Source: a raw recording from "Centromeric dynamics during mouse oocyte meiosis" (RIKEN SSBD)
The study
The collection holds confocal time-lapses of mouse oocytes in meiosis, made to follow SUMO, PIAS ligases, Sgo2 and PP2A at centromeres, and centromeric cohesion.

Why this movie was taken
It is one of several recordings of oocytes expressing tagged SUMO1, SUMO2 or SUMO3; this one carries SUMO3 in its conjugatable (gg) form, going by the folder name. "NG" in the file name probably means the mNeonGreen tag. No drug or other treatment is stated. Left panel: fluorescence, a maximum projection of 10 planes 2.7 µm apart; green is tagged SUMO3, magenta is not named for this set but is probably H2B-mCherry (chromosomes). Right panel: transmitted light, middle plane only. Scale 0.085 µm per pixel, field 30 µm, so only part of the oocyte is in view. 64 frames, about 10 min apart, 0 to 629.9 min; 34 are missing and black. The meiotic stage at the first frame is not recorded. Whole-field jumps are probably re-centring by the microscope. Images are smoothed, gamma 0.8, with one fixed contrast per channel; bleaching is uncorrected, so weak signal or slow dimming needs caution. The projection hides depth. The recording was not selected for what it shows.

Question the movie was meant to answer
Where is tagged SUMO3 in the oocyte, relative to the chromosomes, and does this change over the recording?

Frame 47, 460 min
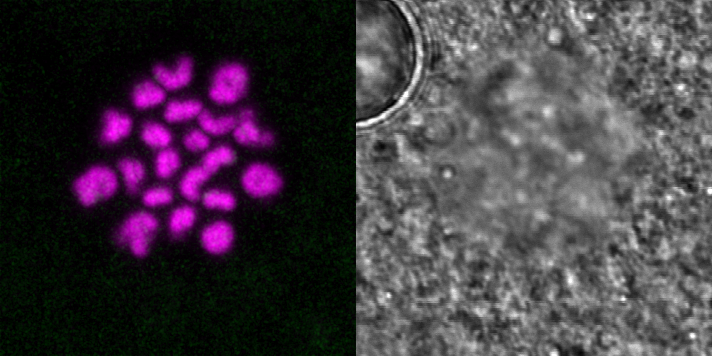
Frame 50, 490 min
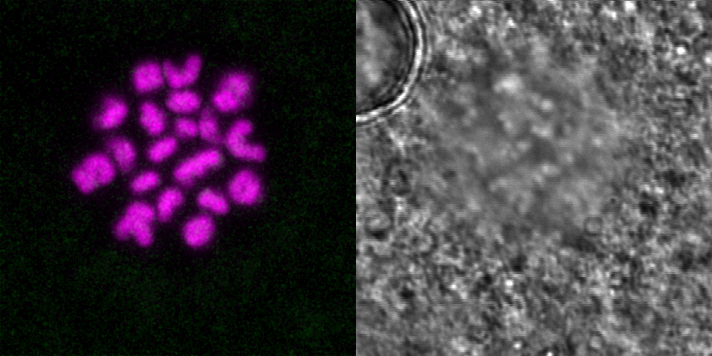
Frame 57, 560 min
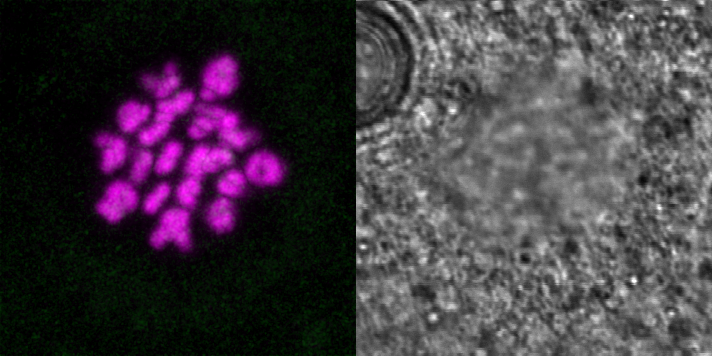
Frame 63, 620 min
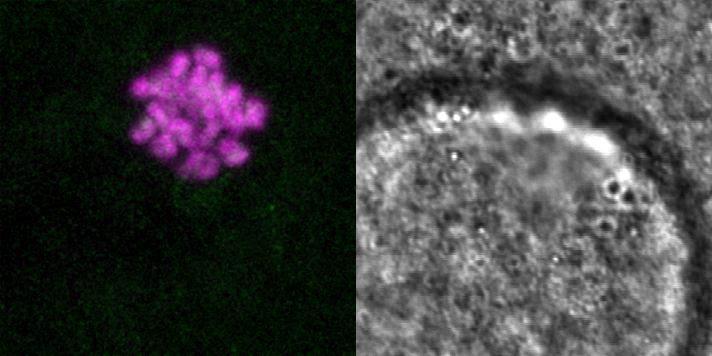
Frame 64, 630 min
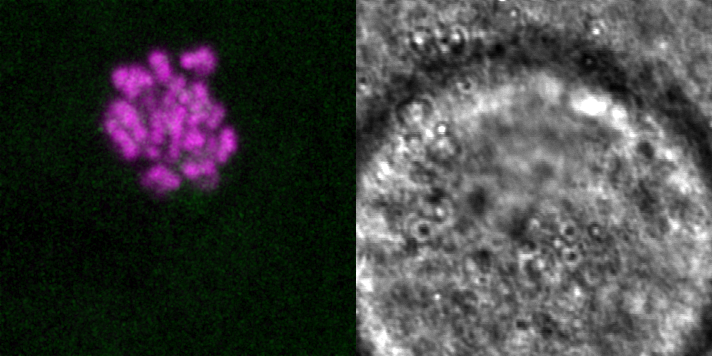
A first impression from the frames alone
SUMO3 returns to chromosomes before anaphase as a broad coat, not as centromeric foci. After about five hours near the detection limit, SUMO3 over the bivalents nearly doubles between 490 and 560 min, while they still look joined. It is several times higher by 620 min (measured in the notes), with chromatin no brighter. The signal is spread over the chromosomes and does not rebuild the end foci seen at 110 min. Bleaching cannot cause a rise. The first step comes before visible homolog separation, so falling CDK1 activity at anaphase does not easily explain all of it. Inference: SUMO ligase/SENP balance may shift on chromosome arms late in metaphase I, possibly on cohesin, condensin or topoisomerase II. Tilt and tighter stacking of chromosomes in the projection could add to it.

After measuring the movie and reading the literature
SUMO3 slowly rebuilds on chromosomes before they separate
In three of four mouse egg cells filmed, a fluorescent tag called SUMO3 increased over the chromosomes in the hours before they visibly separated, strongly in two and weakly in one, but the fourth showed no such rise and the cause is untested.

The claim needs three tests that could not be run: depth correction in the z-stacks, a non-conjugatable SUMO3, and a SUMO inhibitor. What follows is therefore about the amount of tag over the chromosomes, not about conjugation or its cause. One of four SUMO3 oocytes also speaks against the claim.

Tagged SUMO3 fades from the chromosomes after nuclear breakdown. In the main oocyte, green over the chromosomes, corrected for the local ring, stays at 5.0-5.5 units from 290 to 400 min, then climbs to 6.7 at 490, 8.5 at 530, 11.5 at 560 and 30 at 620 min. H2B is flat up to 560 min. Background from gaps between chromosomes gives the same climb. The signal comes to follow the chromatin (correlation 0.26 to 0.63), although bright pixels rise too. About twenty joined bivalents are visible at 560 min, and separated half-sets at 570. The end-on view could hide the first separation at 560, but not explain the rise by 530. It is a ramp from about 400 min, not a step at 490.

In L23, whose bivalents never visibly separate, net green climbs from 2.8 to about 13, as a coat. Its unsubtracted green falls until 380 min, so only the later part is independent of background. L20 rises weakly, with puncta, and shows bright foci after separation. L19 shows no rise before separation. Two SUMO2 oocytes reach only about one unit. In total 3 of 4 SUMO3 oocytes rise early, two strongly, and 2 of 4 as a coat. All four other dividing oocytes gain more after separation, in three not yet at the first separated frame, and later lose it again.

A real gain of tag in those three oocytes is about 65% likely. A growing pool of tag could contribute: cytoplasm brightens late in L20, L23, L19 and L8. Against supply alone, L23 chromosomes brighten while cytoplasm falls and level off while it rises, and L19 cytoplasm brightens without the chromosomes. The maximum projection, tilt and floor clipping could change the size of the rise and are not excluded as contributors. Ligase or SENP shifts, CDK1 and arm substrates are untested.

The probable source, Ding et al. 2018, is known here only from a citation; its title already places SUMO after anaphase. The nearest paper opened shows SUMO-2/3 on chromosomes at metaphase I and anaphase I in fixed mouse oocytes, and worm mitosis shows a metaphase rise. What is left is a slow, variable ramp before separation in three oocytes from one recording date.

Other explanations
1. Growing pool of NG-SUMO3 (expression or maturation), chromosomes merely reporting supply: about 40% as a major contributor, compatible with a real rise. FOR: cytoplasmic green climbs late in L20 (about 2 to 18), L23 (2 to 13), L19 (3 to 25), L8 (0.2 to 8); in L20 it rises together with the chromosomes, and in L24 by about 20%. AGAINST: in L23 chromosomes brighten while cytoplasm falls (250-490 min), then level off (11.5 to 12.8) while cytoplasm more than doubles (5.8 to 13.0, 570-630 min); in L19 cytoplasm doubles with no chromosomal rise.
2. Projection, tilt, stacking or depth: about 20% as the main cause. FOR: end-on spindle in L24, turning plate in L23, tightening, move to the cortex, ten planes 2.7 µm apart reduced to a maximum. AGAINST: H2B in the same mask does not rise in L24; no jump at 570 min when half-sets overlap. Needs the z-stacks.
3. H2B-mCherry bleed-through: under 10% for the rise, possible for part of the faint floor. AGAINST: green/H2B ratio more than doubles at constant H2B.
4. Anaphase already begun at 560 min: about 25% for that one point; it cannot explain the 410-530 min rise.
5. Display floor clipping: certainly distorts folds; cannot by itself create the unsubtracted rise in the mask.

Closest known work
Nearest opened: PMC11496499 (passages read): mouse oocytes, fixed, SUMO-2/3 on chromosomes at pre-MI, MI and AI, and on arms at MII. Same: chromosomal SUMO2/3 in MI and AI. Differs: no live time course or late-MI rise in the passages read.
PMC4268692 (passages read): mCherry-SUMO(GG) live in C. elegans first mitosis; chromatin SUMO rises during metaphase (UBC-9 and PIAS GEI-17 dependent) and falls rapidly in anaphase through ULP-4. Same: rise before anaphase. Differs: mitosis, and loss instead of gain at anaphase.
PMC9194678 (passages read): SUMO at pericentromeric heterochromatin of maturing oocytes and gathering around chromosomes after meiotic resumption.
PMC6138424 and PMC6679583 (search openings only): SUMO in C. elegans oocyte meiosis.
Ding et al. 2018: probable source, not opened.
Left as new, if not in Ding et al.: the slow pre-separation ramp of tagged SUMO3 in 3 of 4 live oocytes.

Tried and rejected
Bleed-through, ring background, between-chromosome background and shifted-mask background were tested; none removes the rise in L24 or L23. The same measurement recovers the visible early foci (net 27.7 at 110 min) and gives about 0 in L20 at 330 min and in L19 at 120-420 min, so it reports presence and absence. A step beginning at 490 min was rejected for a ramp from about 400 min. L23 frame 27 (green and H2B both dim) was treated as an outlier. Ring-subtracted values in L12 (frame 54 on) and L8 (frame 58 on) are negative and were discarded: bright green objects without chromosomes probably enter the ring. A SUMO1 movie was not opened. PMC3322456, a guessed id, was not available. Not possible here: z-stack correction, non-conjugatable SUMO3, SUMO inhibition, confirmed APC/C arrest.

